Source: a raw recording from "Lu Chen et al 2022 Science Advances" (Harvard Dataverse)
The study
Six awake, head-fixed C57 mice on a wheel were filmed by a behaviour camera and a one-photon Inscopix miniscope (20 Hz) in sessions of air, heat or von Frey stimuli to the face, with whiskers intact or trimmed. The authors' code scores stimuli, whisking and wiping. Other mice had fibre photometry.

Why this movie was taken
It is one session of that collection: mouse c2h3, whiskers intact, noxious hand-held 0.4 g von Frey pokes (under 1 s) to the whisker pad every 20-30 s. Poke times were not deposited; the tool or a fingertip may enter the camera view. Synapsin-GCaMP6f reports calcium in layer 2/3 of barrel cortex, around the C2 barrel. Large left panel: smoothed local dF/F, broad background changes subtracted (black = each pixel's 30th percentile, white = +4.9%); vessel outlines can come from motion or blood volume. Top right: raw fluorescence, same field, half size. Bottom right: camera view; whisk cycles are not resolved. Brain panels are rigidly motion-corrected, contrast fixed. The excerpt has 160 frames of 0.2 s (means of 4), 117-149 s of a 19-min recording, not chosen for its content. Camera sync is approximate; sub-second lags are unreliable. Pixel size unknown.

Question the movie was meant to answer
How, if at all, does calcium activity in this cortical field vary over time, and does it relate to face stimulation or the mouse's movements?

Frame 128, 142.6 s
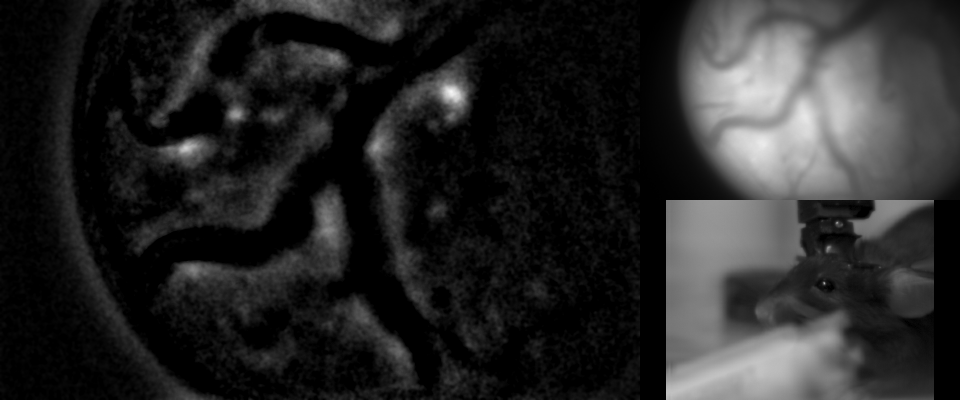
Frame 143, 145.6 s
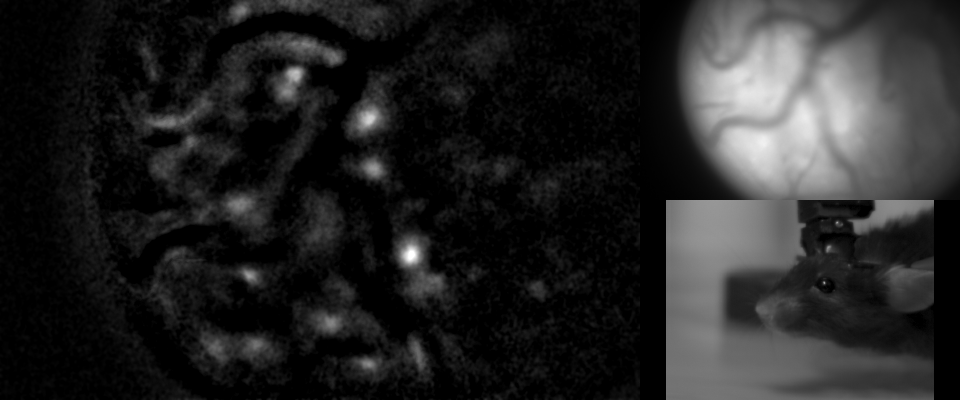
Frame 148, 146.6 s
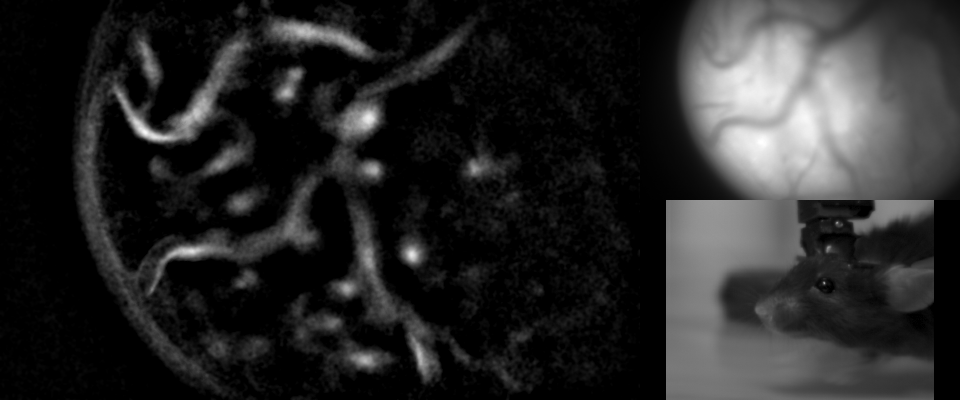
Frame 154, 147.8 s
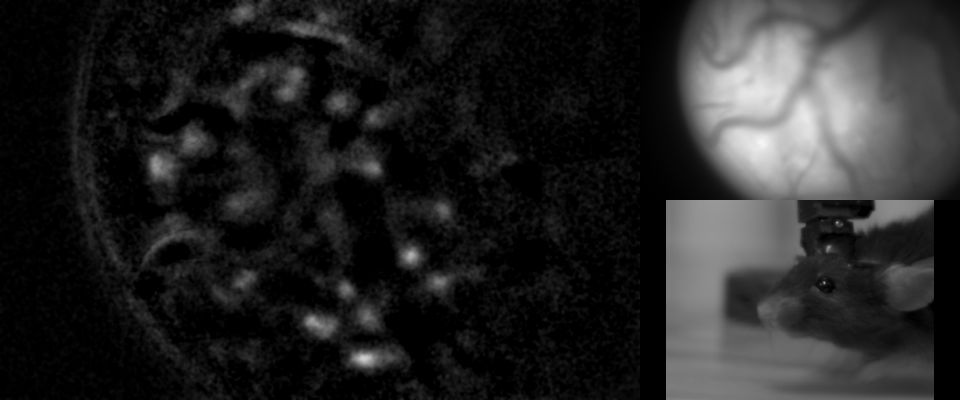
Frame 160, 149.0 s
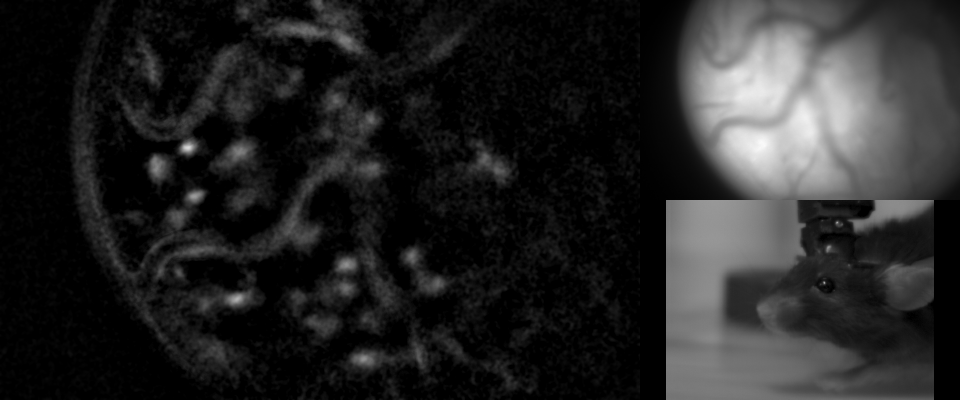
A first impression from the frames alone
Vessel contrast flips too fast, and during stepping, to be simple locomotion-driven dilation. Frames: vessels go from fully dark (144.4 s) to bright (146.6-147.0 s), almost vanish by 147.8 s, are dark at 148.2 s and bright again by 149.0 s, with stepping throughout. They are also bright at 118.8 s during stepping, and brighten from 131.3 s about when the wheel stops rather than clearly after it. This weakens the summary's rule that darkening follows movement by about a second. Established: functional arterial dilation usually takes a second or more, and venous volume is slower still. Inference: a faster process is mixed in. It could be intracranial pressure squeezing surface veins as the trunk tenses, axial brain motion changing focus, or fast vasomotion. If so, the field-wide fluorescence swings partly report body mechanics.

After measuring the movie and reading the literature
Fast vessel flicker is probably ordinary vessel widening
Surface vessels in this mouse's cortex darken and brighten every few seconds while it walks, and their measured width changes with the brightness at a speed like published vessel dilation, although what drives each swing was not tested.

What was not tested comes first: nothing here identifies what drives each swing. There is no pressure, muscle, reflectance or calcium-independent signal, and the excerpt (4-frame means, 32 s of 19 min) offers one flagged episode in one mouse.

The vessels do swing between dark and bright while the mouse steps. The raw vessel-to-tissue ratio goes from -3.5% at 144.0 s to +1.75% at 146.8 s, -1.0% at 148.2 s and +0.27% at 149.0 s, well above noise. The reader overstates the end: the second dark phase is shallow, and the clipped panel turns small crossings into flips. Half-cycles last 2.8 and 1.4 s. The bright plateau starts at about 133.3 s, after the limbs stop; 131.7 s is a brief separate swing.

Vessel calibre is the best reading. Depth and width rise and fall together in 6 of 6 movies, with a model-free width agreeing in 4 of 4 segments. Simulated haze or darkening barely alters width, and blur makes vessels wider but shallower, the wrong sign, in 6 of 6 movies. Averaging or display cannot create the raw width change.

Evidence against a pure calibre account is reported too. In this movie a haze-insensitive focus index follows vessel depth (r -0.87), and the lens edge moves half a pixel. By rough scaling this is too small to explain a 9% width change, and its sign differs among movies, but some motion is probably mixed in.

The speed is ordinary. Awake pial arteries reach maximum diameter 1.3-2 s after a 0.3 s whisker stimulus, by 7.5% (PMC7481125). Vessels are wider when moving than when still in 5 of 5 movies with still epochs, and deepest at 123.6-124.9 s in 6 of 6 within 118-131 s. Pokes were not timed, so stimulus-locking is inferred.

Body mechanics are not required but not excluded. At rest this mouse's vessel depth still varies by 5.6%, yet that is far below the flagged 31%, and it correlates with tiny camera motion at some lags. A pressure component would also narrow veins.

I withdraw any claim that calcium leads dilation by about 2 s: random windows give the same 1.8 s, and the lead beat a shift null in only 4 of 6 movies.

The reader is right that a strict one-second rule fails and that field fluorescence is likely partly not calcium. That caveat is known: activity-independent GFP shows haemodynamic occlusion of similar size. The source paper was not found; the record's captions only warn of vessel outlines.

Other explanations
1. Display clipping/averaging alone: excluded as sole cause, since raw panel and width show it. It exaggerates abruptness. Spots in the dF/F panel track vessel depth at about zero lag in c2h3 (r 0.77), so they may be partly contaminated.
2. Axial motion/defocus as main cause: about 7%. FOR: focus index r -0.87 in c2h3, and -0.81 in c2h4; fine texture amplitude r 0.98; lens edge shift r 0.72. AGAINST: blur would make vessels shallower when wider; focus-index sign is inconsistent across movies (-0.87, 0.01, -0.56, 0.71, 0.10, -0.81). A small motion part is likely in this movie. Better focus plus added haze could in principle mimic narrow-and-shallow.
3. Haze or brightness change alone: about 5%; cannot change width.
4. Intracranial pressure squeezing veins while the trunk tenses: about 10% as main driver at 144-149 s; width cannot exclude it since squeezing narrows vessels. AGAINST: vessels are wider when moving (5 of 5); slower or smaller fluctuations persist at rest. FOR: resting depth also correlates with tiny camera motion at some lag (r up to 0.64, 0.59, 0.72 in the three movies, uncorrected best lags on short stretches), so rest does not prove independence from the body.
5. Strict movement-then-1-s darkening: too simple here; contrast varies while stepping continues. Paw motion to depth in c2h3 123-139 s: r 0.88 at lag 0; back motion r 0.83 at 1.0 s.

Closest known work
Nearest: PMC7481125 (opened, passages): awake pial artery dilation peaks at 1.3-2 s, 7.5%. Same speed and size; differs: OCT, brief whisker stimulus, still mice, arteries only.
PMC12119086 (opened, passages): GFP control shows haemodynamic occlusion as large as activity signals, linked to vessel cross-section and behaviour. Same principle; differs: V1/ACC, two-photon and widefield.
PMC11931294 (opened, passages): locomotion gives an early HbT fall in a large draining vein before rises in barrel-cortex vessels; cites pressure rising with locomotion. Differs: locomotion onset averages, reflectance imaging.
PMC12361817 (opened, passages): transient 0.05-0.25 Hz vasomotion in awake mice, artery-to-vein delay about 0.33 s. Differs: speckle; weakest in veins.
Not opened: PMC4181491 (opening only): most dural vessels constrict in locomotion.
Left as new: only that this miniscope recording shows such swings within one bout of stepping; no new mechanism.

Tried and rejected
Fluorescence-to-vessel lag near the pokes: withdrawn. My windows alone yield 1.8 s on average (null mean 1.80, sd 1.46 s); near the second poke it was 2.6, 2.2, -2.8, 3.0, 1.4, -1.0 s. Fluorescence leading depth beat circular shifts in 4 of 6 movies, failed in c2h2 and c2h4 (p 0.31, 0.58), and mismatched movies often matched as well: not evidence of neural drive.
Whole-field sharpness: mirrors vessel contrast (r -0.98). Scale change: sd 0.07%, r -0.46. Movement correlation during stepping only: about 30 frames in the flagged window, inconsistent sign and lag. Spot calcium in the dF/F panel: contaminated. Wheel motion while the tool is in view: contaminated; poke times unverified, especially c2h2.

